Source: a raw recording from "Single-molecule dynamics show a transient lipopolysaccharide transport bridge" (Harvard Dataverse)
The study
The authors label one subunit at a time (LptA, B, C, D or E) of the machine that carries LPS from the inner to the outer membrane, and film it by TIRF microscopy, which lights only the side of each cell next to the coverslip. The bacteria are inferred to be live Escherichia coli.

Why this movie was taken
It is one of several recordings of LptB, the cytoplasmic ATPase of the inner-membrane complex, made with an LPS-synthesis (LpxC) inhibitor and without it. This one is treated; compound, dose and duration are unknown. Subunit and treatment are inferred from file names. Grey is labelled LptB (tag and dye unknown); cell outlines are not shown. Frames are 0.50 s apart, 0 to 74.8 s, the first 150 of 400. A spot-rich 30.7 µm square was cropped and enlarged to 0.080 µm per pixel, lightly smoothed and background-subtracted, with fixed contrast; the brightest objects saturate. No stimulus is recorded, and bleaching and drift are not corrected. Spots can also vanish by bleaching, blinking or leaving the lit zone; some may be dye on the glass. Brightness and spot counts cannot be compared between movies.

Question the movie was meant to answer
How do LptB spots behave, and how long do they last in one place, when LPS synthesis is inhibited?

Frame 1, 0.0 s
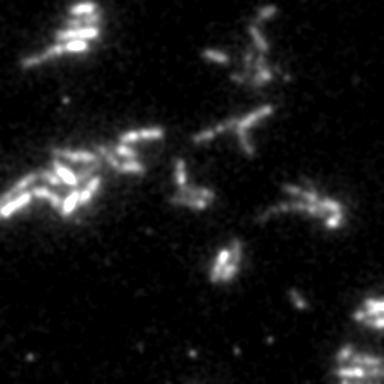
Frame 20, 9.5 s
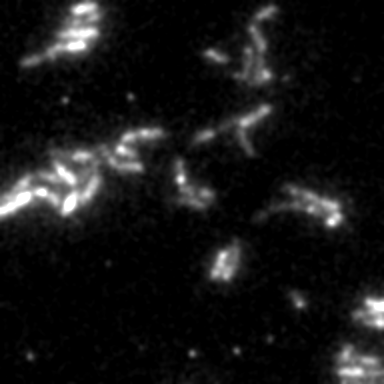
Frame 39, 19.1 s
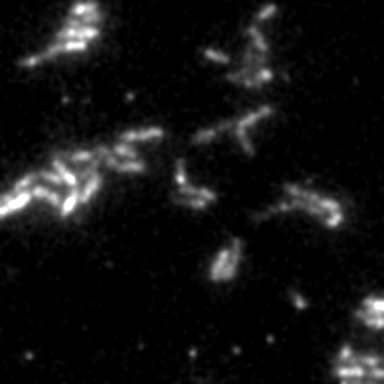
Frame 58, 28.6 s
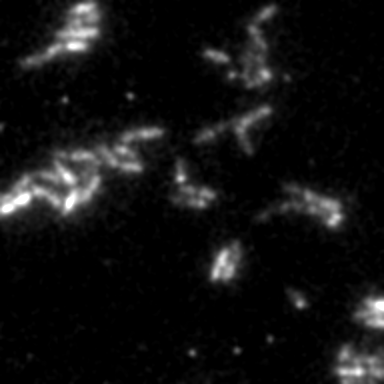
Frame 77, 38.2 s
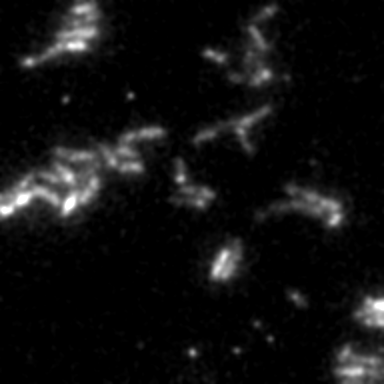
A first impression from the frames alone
Inhibited cells carry a smooth LptB signal with few lasting foci, unlike the speckled untreated cells. In this movie LptB stays nearly continuous along most rods while local maxima form and disperse. The summary reports the same smoothness in all four treated recordings and speckle in both untreated ones: momentary departure from the time average is about 18-22% with inhibitor and 47-49% without. From other work, LpxC inhibition leads to loss of LptA and LptD, so a shift of LptB from bridged, stationary complexes to mobile unbridged ones would fit. Denser labelling in the treated samples could produce the same smoothness, and the sibling comparison is not visible in these frames.

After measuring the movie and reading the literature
Drug-treated cells show steady haze over LptB spots
In all four movies of bacteria treated with an inhibitor of lipopolysaccharide synthesis, labelled LptB looks smoother than in the two untreated movies, in a way that fits ordinary LptB spots under an added steady glow of unknown origin, with no sign that the spots turn over faster.

What could not be tested comes first. These movies hold no free-dye, unlabelled-strain or matched-density control, and the two untreated movies look like one preparation. An effect of the drug itself, and the mechanism, remain unproven.

What is seen: LptB, the motor of lipopolysaccharide export, looks smoother in 4 of 4 treated movies than in 2 of 2 untreated ones. Temporal variation is 0.20-0.26 against 0.42-0.48. In brightness-matched patches covariance over mean is 0.4-1.2 against 5.3-7.7, without overlap of the 10-90% ranges. Drift, bleaching, focus and saturation do not explain it.

The reader proposed that LptB leaves stationary bridges and roams. Faster turnover would shorten the fluctuations; in 4 of 4 treated movies they are as slow or slower. Roaming single dyes in the membrane should also flicker far more: simulation gives 14-23 at 0.01-0.2 um2/s, although this leans on glass spots as the brightness standard.

Two simpler causes remained: denser labelling or added haze. Both match the amplitude and the autocorrelation. They differ in skewness, which density lowers and haze leaves alone. Treated movies give 0.79-1.09 and untreated 0.87-1.08; haze models give 0.84-1.11 and four- to eight-fold density 0.27-0.54. All four treated movies side with haze. Untreated movies diluted to 30-50% of their fluctuation also reproduce treated focus number and duration, so shorter or fewer detected foci need no faster unbinding.

Against this reading: the model makes foci 2-3 times dimmer on the display, which glass spots do not clearly show; main and other3 decay somewhat slower than the model; model noise was chosen by hand; lower fast noise in treated cells also suits denser labelling. Long-lived maxima overlap between conditions at a low threshold, so 'few lasting foci' is threshold-dependent.

Processing matters. Each crop was chosen for spots, smoothed, stripped of a static background and given its own contrast. That cannot easily create the skewness match or the relative fluctuation difference, but it can hide a gain change and make foci look dimmer and fewer. TIRF projection at a different angle could add the haze. Only 150 of 400 frames were used.

The comparison belongs to Figure 3c of the source paper, which could not be opened. The nearest paper opened, PMC8727689, already reports loss of LptA and LptD under LpxC inhibition. Leaky cells taking up dye (PMC10998244) is a plausible, untested source of haze. 'Artefact' is a judgement at about 55%, not a demonstration. A free-dye control with inhibitor would settle it.

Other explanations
1. Denser labelling alone with display scaled down (about 10%). FOR: 4- to 6-fold sums of untreated patches match treated Q (0.90-1.90) and keep the autocorrelation, so neither tests density; in-cell fast noise/mean is lower in treated movies (medians 0.68-0.96 computed at quartile to median level against 1.98-2.79), as lower display gain would give, although moving foci inflate the untreated value. AGAINST: skewness 0.79-1.09 in 4 of 4 treated movies against 0.27-0.54 expected; glass spots not 4-6 times dimmer. Glass-spot noise is no clean gain test: 0.5-1.9 treated, 0.33-2.64 untreated. 
2. Release of bridged LptB into a mobile membrane pool, the reader's reading (about 15% as a contributor, about 5% as main cause). FOR: LptA and LptD disappear under LpxC inhibition (PMC8727689); fewer bright foci at fixed threshold. AGAINST: Q about ten or more times below simulated membrane diffusion at 0.01-0.2 um2/s; this rests on the glass-spot brightness, and a 2-3-fold lower gain would shrink but not close the gap. No faster decay in 4 of 4 treated movies. Bound fraction was not measured.
3. Deeper illumination or thicker cells (about 15-20%). FOR: adds haze; LpxC-inhibited cells can be wider. Untested: no angle metadata.
4. Immobile LptB (under 5%): simulated Q 6 and lag-4/lag-8 autocorrelation 0.82/0.61 against 0.48-0.58/0.24-0.35.
5. Drift, focus, bleaching or saturation alone (under 5%).

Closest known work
Nearest opened: PMC8727689. LpxC inhibitor LPC-058 makes E. coli LptA and LptD barely detectable within 60 min of growth arrest, and the authors infer disassembly of the machine. Same system and treatment class; western blots only, no LptB imaging or dwell times in the passages read. What is left as new here is only a description: smoother LptB images in 4 of 4 treated movies, with unchanged fluctuation time scale.
PMC10842706 (source; tried, not available): same movies and comparison by the record; results unread.
PMC10998244 (opened): five LpxC inhibitors change E. coli shape and raise propidium iodide uptake after 5 h at 1.5x MIC; supports the leakier-envelope source of haze; no Lpt imaging found.
PMC11458178 (opened): the source paper appears in its reference list.
PMC12738788, PMC13742822, PMC10794137 (opened with search words): nothing on live-cell Lpt dynamics found.
PMC7237710 (search result only): thanatin impairs Lpt assembly and LptA stability.

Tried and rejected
In-place tracking of all local maxima: mean durations 1.34-1.92 s, no separation; long-lived maxima overlap at low threshold, which speaks against 'few lasting foci'.
Early against late halves: the fall in mean intensity is too small to test density.
Time-shifted sums as a density control: false anticorrelation; replaced by sums of different patches at the same time. 
Autocorrelation as a density test: dropped, since a check shows density leaves it unchanged.
First diffusion simulation, 6 repeats, noisy; repeated with 25.
Glass-spot brightness and plateau noise as gain tests: too few and too scattered.
Single-molecule bound fraction and diffusion constant: not attempted, labelling too dense at 0.5 s per frame.

